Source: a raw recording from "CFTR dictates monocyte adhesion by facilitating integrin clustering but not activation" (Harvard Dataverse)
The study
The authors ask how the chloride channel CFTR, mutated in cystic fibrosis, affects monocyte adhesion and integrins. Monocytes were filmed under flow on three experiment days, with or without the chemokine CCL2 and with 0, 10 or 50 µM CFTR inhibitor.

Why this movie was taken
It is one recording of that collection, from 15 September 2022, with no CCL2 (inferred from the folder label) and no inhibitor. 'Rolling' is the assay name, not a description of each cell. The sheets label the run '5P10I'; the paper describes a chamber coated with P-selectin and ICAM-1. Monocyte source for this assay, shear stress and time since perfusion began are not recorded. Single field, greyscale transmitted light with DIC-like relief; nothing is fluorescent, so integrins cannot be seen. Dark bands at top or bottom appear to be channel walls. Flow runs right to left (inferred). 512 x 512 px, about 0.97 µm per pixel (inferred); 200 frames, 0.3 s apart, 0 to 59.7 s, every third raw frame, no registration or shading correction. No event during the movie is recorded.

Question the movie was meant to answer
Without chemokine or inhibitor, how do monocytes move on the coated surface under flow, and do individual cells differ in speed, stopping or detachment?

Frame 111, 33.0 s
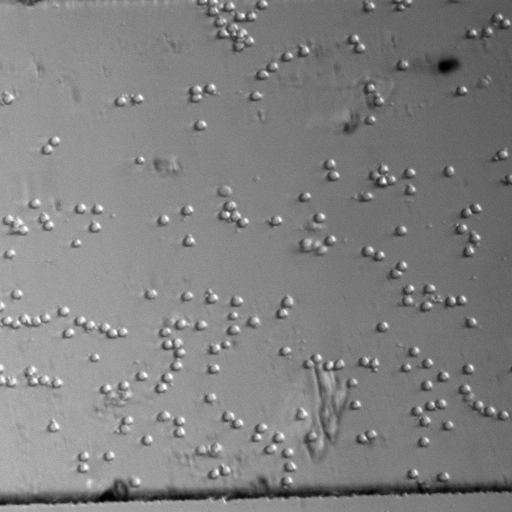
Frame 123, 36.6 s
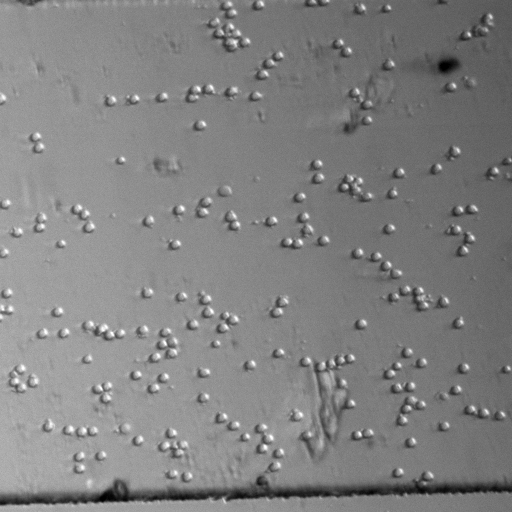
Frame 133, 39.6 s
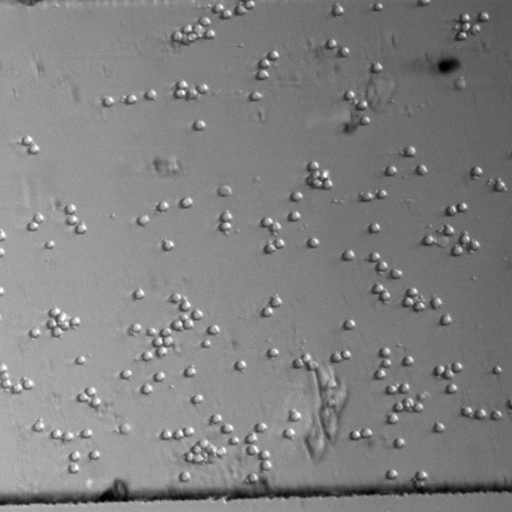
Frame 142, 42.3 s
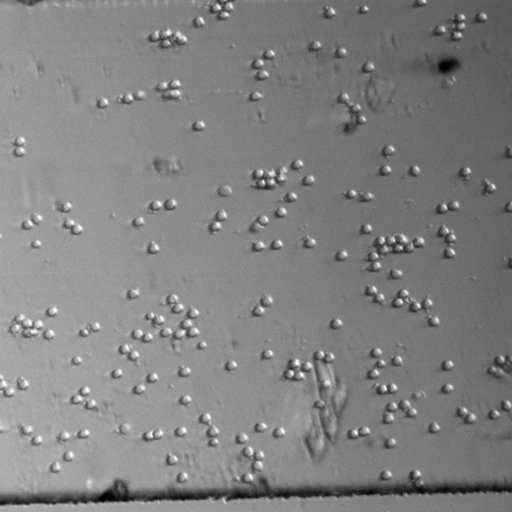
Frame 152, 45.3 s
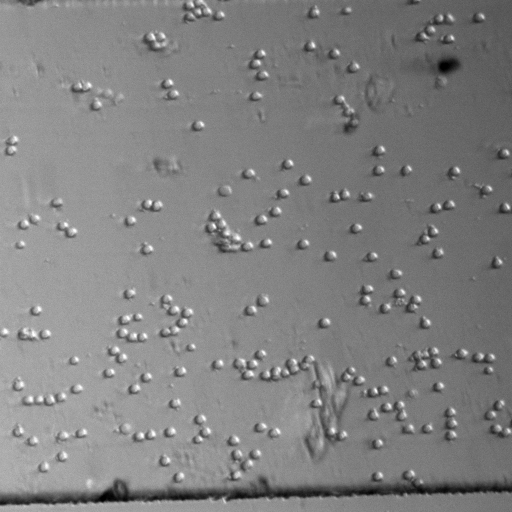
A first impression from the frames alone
A rolling monocyte slows over about ten seconds to near-arrest without added CCL2, while its neighbour rolls on. Seen in frames: the cell rolls at roughly 1 µm/s from 33.0 to 36.6 s, about 0.4 µm/s until 44 s, and then advances only 1-2 µm by 59.7 s (read from contact sheets). The cell ahead leaves at a few µm/s. In the later close-ups a small particle stays on the arrested cell's downstream side, so the cell is probably not rotating and not merely rolling very slowly. The earlier notes mention only an upper-channel single that stopped near 4.8 s, so this looks like a second transition within the movie. Established: PSGL-1 engagement can partly prime β2 integrin, and ICAM-1 is on the coating. Inference: a gradual decline fits accumulating bonds or integrin priming better than hitting an obstacle. A locally dense coating patch or many selectin bonds would look the same.

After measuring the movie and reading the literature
One rolling monocyte slows smoothly to a creep
Without added chemokine, one monocyte rolling on an adhesive surface slowed smoothly over about 20 seconds to almost no movement, but the only other cell followed through that same spot slowed there too, so the movie cannot say whether the cell or the surface was the cause.

The first reader saw a real event, in one cell. Without added CCL2, a monocyte just downstream of a never-moving oval cell rolled at 2.1 um/s near 29 s, 0.8-1.0 um/s at 33-36.6 s, about 0.4 um/s at 42 s and under 0.1 um/s after 47 s, creeping 1.1 um in the last 15 s. A single exponential with a 7 s time constant fits better than a broken line. The slowing lasted nearer 20 s than 10.

The obvious artefacts fail. The field does not drift, the oval cell is stationary, and other moving cells hold about 2 um/s, so the flow did not drop. A clump struck at 42-44 s; it carried off the neighbour while this cell stayed. Showing every third raw frame cannot create the slowing.

The cause is untested, and one result counts against a cell-intrinsic reading. The reader said that other cells stopping at the same spot would refute it. Of two tracked cells that entered the spot, both slowed: the previous one to about 0.45 um/s, before speeding up and leaving. Only 5.4% of passages in this field are so slow. The field as a whole shows no correlated speeds within 3 px, though slow passages are shared somewhat more than expected (6.1% against 1.9%, overlapping samples). A sticky spot is therefore a serious rival. Neighbours also touched the cell during parts of the slowing, but it continued after contact ended. The particle argument against rotation is weak: 1.1 um of advance would rotate the cell only about 11 degrees (arithmetic).

The event is not special to this condition. The same automatic test finds gradual slowdowns in 5 of 5 other movies, with and without CCL2 and inhibitor, and 45 of 96 over all six movies later reverse. Lasting arrests per 1000 rolling cell-seconds are 0.79 here (4 events) and 0.87 in an uninhibited CCL2 movie (8 events). Most were not checked by eye, and flow and density differ between fields, so these are not treatment effects.

My reading is ordinary bond strengthening in a selectin-rolling cell, at about even odds (inference). Selectin-driven LFA-1 extension that slows neutrophils and supports arrest without chemokine is already described, as is a chemokine-free adherent minority of monocytes on VCAM-1. The source paper could not be opened; the record does not describe this event. A beta2-blocked repeat, a P-selectin-only surface and repeated passes over the same spot would separate the readings.

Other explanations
1. Locally sticky spot, about 35%. For: 2 of 2 tracked visitors slowed there. The previous cell went from 1.33 to 0.45 um/s over frames 73-101, with fitted end point x 368.3 px against 370.4 for the target. Only 5.4% of sampled passages in this field are that slow (<0.5 um/s), and other cells were slow at 6.1% (n=164) of passages where one cell was slow against 1.9% (n=3010) elsewhere (samples overlap and may include the target site, so no significance is claimed). This partly meets the reader's own refutation test. Against: the previous cell sped up to 2.25 um/s and left by frame 109; a cell 10 px below went 1.49 um/s; average speed fluctuations of cells within 3 px are not correlated (r = -0.02, null 0.007 +/- 0.041).

2. Contact with neighbours as the main cause, about 10%. For: contact during the first slowing and again at frames 129-141. The previous cell also had close neighbours. Against: speed fell from 1.01 to 0.65 um/s with 0 of 14 frames in contact, and kept falling after frame 148.

3. A remnant left by the previous cell, or a platelet-like body or protrusion acting as anchor, about 5%. The downstream body appears near frame 119-121 and moves with the cell; neighbours hide the area beforehand.

4. Flow drop, drift, or cell replacement: excluded in the main movie.

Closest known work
Nearest: PMC3392659 (opened in passages; review, neutrophils): selectin engagement shifts LFA-1 to intermediate affinity, which 'facilitates deceleration of neutrophil rolling' and can trigger firm arrest with enough ICAM-1. Same: slowing before arrest without required chemokine. Differs: neutrophils and chiefly E-selectin. Left as new: only one speed curve for a monocyte on this coating, with no mechanism.

PMC1839892 (opened in passages; in silico): reports that Smith et al. saw a small fraction of human monocytes adhere without chemokine on VCAM-1 with or without P-selectin, perhaps pre-activated during isolation. Differs: VCAM-1; no single-cell slowing curve for it in the passages read.

PMC9692129 (opened in passages): beta2 activation of neutrophils on P-selectin under flow, local within sub-seconds and global over minutes, enhanced by ICAM-1. Differs: integrin reporters, not rolling cells. It cites DiVietro 2001 (not opened) on progressive activation of neutrophils rolling on P-selectin/ICAM-1 with IL-8.

PMC5291781 (opened in passages): calcium flux in neutrophils firmly adhered to P-selectin without chemokine. Differs: cell type, no approach kinetics.

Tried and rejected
Cell replacement by the clump (rejected). Drift and flow change in the main movie (rejected). Visible surface object at the spot (not found). Patchy coating: speed correlation negative, but slow passages are somewhat more often shared, so not rejected. The idea that CCL2 arrests are abrupt and untreated ones gradual was dropped: transition times overlap (untreated 0.9-4.5 s; CCL2 without inhibitor 0.9-3.0 s; CCL2 10 uM 0.3-13.5 s) and the measure depends on threshold. The first arrest count in NA field 1 was inflated because its cells moved slowly until about 20 s; only frames from 70 on were used later. CCL2 10 uM field 2 moves slowly throughout and has an image shift that breaks tracks, so its high counts are not read as biology.

